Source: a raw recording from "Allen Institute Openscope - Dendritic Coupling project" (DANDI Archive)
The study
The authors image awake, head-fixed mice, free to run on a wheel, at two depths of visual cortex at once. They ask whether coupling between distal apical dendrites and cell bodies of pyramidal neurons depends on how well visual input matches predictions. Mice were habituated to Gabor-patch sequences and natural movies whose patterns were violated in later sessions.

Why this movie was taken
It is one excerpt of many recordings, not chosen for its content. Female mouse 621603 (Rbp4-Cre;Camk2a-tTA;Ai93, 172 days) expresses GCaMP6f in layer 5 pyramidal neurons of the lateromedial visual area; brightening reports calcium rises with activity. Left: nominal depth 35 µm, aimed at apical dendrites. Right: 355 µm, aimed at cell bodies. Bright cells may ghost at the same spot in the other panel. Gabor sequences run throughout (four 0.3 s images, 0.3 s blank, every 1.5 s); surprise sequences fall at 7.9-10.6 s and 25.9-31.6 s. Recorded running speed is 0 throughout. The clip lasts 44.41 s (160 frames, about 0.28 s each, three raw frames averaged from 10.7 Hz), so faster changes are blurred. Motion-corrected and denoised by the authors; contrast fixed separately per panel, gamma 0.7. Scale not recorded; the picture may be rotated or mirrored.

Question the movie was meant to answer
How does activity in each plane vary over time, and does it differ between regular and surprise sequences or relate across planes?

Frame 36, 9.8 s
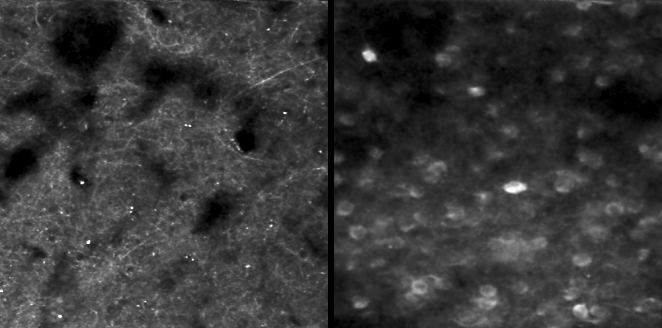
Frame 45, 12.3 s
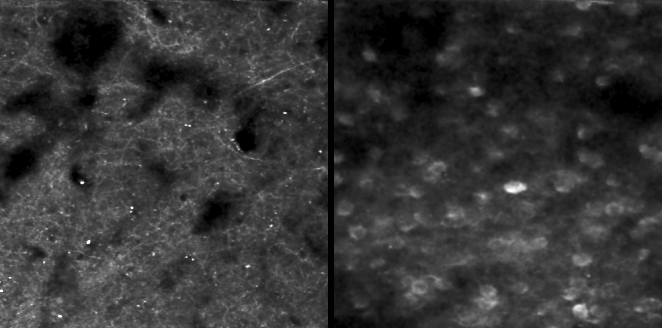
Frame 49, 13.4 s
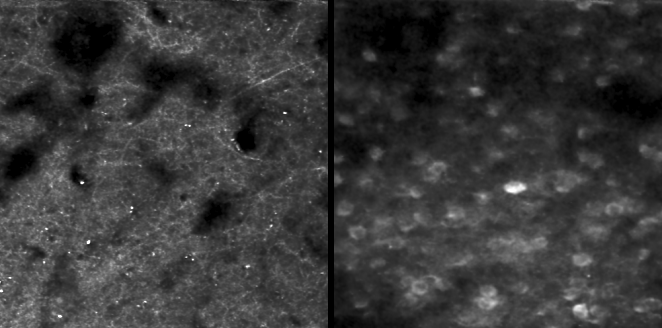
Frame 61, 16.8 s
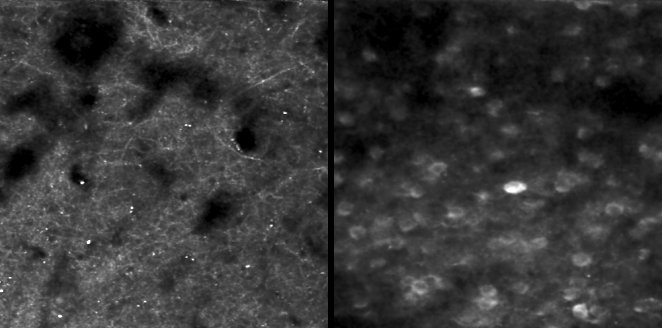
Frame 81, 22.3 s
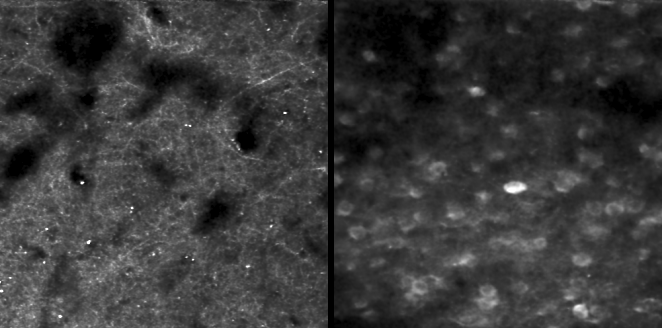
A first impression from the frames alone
One layer 5 soma has its strongest or longest activity in both surprise periods, with a similar delay. Seen: the soma that climbs from about 8.9 s and saturates near 9.5 s sits at the same place as the 'distant compact soma' that builds up from about 27.1 s and stays raised past 31 s. The notes treat these as separate responders. Both rises start about 1.0-1.2 s after the surprise onsets (7.9 and 25.9 s). Raised signal lasts longer in the longer surprise period, and the cell is near background in most regular-sequence frames between and after. Inference: it may be a prediction-error or surprise-modulated neuron that accumulates calcium over repeated violations. Caveats: it is moderately raised at 0.0-2.2 s during regular sequences, there are only two surprise periods, and it was picked after looking at many cells.

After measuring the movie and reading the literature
One neuron's biggest signals fall during surprise images
One deep-plane nerve cell out of 54 active ones gave its two largest calcium rises of the clip in the two surprise periods, and its largest rise in a clip two days later again fell in a surprise period, but the delays varied and the second clip alone is no better than chance.

The claim needs many surprise runs, image identities and pupil size; none is available in 44 s clips. The only independent test, the same cell in a second clip, is not significant alone (p = 0.14-0.24). What follows is about one cell of 54.

Seen: a compact deep-plane soma in LM gives its two largest calcium rises in the two surprise periods, 519 and 307 raw units against a regular-sequence maximum of 217 and noise of about 5. It stays in place, is not saturated and is not a ghost of the superficial plane. With the cell masked, its surroundings are stable at its peak.

The responses are less alike than reported. The first is one sharp burst; the second climbs in steps, at half height 2.3 s and peak 3.7 s after onset, against 1.6 s for both in the first. A faint rise precedes the second surprise by about 5 s, and the cell is active in regular sequences during the first 5 s.

Two days later the same soma is recognisable (r = 0.94). Its one large burst again falls in a surprise period, but about 4.5 s after onset; the other period brings only a weak swell. So 3 of 4 surprise periods hold a large event, at delays from about 1 to 4.5 s.

Could selection explain this? The cell ranks first of 54, with p about 0.02 after correction for cell number, and first of 39 matched cells over both clips, corrected p about 0.05. These do not cover the choice of window or of pattern. Against it, the population shows nothing: nominally significant cells number 3 of 54, 4 of 76, 7 of 84 and 2 of 34 in four Gabor movies, close to 5%, and preference does not carry over across 39 matched cells.

I put chance overlap at 50%, a real preference of any cause at 45%, and imaging causes at 5%. The preference, if real, could be a violation signal or plain tuning to new Gabor positions and orientations; the companion study warns of this for single cells. Accumulation over violations is not supported.

Averaging three raw frames and the authors' denoising blur timing below about 0.3 s and could soften onsets; I see no way for them, or for the projection to one plane, to place large events in surprise periods. Excerpting matters more: each clip holds two surprise runs, and what came before time 0 is unknown.

The nearest opened paper, PMC10860604, already reports L5 somata in V1 that discriminate violating sequences. What remains is a possible LM example. This cell's whole-session trace would settle it.

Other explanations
1. Violation or prediction-error signal, about 20%. For: 3 of 4 surprise periods hold its large events; corrected p about 0.02 and 0.05. Against: no fixed latency, one of four periods nearly empty, activity at 0-5 s, faint rise before S2, not locked to each sequence (means per surprise sequence: S1 56, 314; S2 48, 166, 235, 132; next session 7, 34, 35, 29 in the first period approximately, and 24, 26, 2, 332 in the second).
2. Feature tuning, about 20%: in the companion design the violating image has new Gabor positions and orientations, so a matching receptive field fires without any error computation. For: the companion authors state this confound for single cells. Against: not every surprise sequence evokes an event. Image identities are absent, so untested.
3. Arousal, about 5%. Speed is 0; pupil absent. Against: panel mean shows no surprise rise (p = 0.14 and 0.47).
4. Motion, focus, crosstalk or denoising, about 5%. With the cell masked, surroundings are stable at its peak (frame correlation 0.962 and 0.968 at frames 35-36), but frames 32-33 dip to 0.77 and 0.87, when a neighbour about 70 px away fires. Correlation of trace with frame similarity -0.13; superficial panel follows with slope 0.06, r = 0.61, as a ghost of the deep cell would; no duplicate frames.
5. Accumulation over repeated violations (reader): S2 builds over 3.7 s, but S1 peaks early and the second clip has one late abrupt burst; not supported.

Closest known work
PMC10860604 (opened), nearest: Rbp4 L5 and Cux2 L2/3 cells with GCaMP6f, Gabor sequences with violating images. Same: individual L5 somata prefer violating or matching images more often than chance. Differs: V1, one plane at a time, about 30 blocks per session; L5 somatic preference shrinks and shows no significant correlation between sessions. Left as new here: only a possible further example in LM, seen in two clips two days apart. PMC10192216 (opened): dataset paper of that study; inconsistent runs of 3-6 s, about 7% of sequences; Fig 5 caption describes responses to consistent and inconsistent sequences. PMC9981605 (abstract only): unexpected orientations raise response gain in V1. PMC11787536 (abstract only): unexpected events in VIP and excitatory cells.

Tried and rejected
Saturation, drift, crosstalk, duplicate frames. Population surprise response in four Gabor movies: none. Carry-over of surprise index in matched cells: none. Locking to each 1.5 s sequence: none. Excess of cells with both surprise peaks above regular: 3 v 1.24 expected, not significant. Crude deconvolution: 61-65% of upward drive in the 19% of time that is surprise, but with the same selection bias. Day-157 session: cell not findable. Correction: my first draft called the result uncorrected for cell number; a check adds that correction and it came out in the cell's favour, so chance was lowered from 60% to 50%.

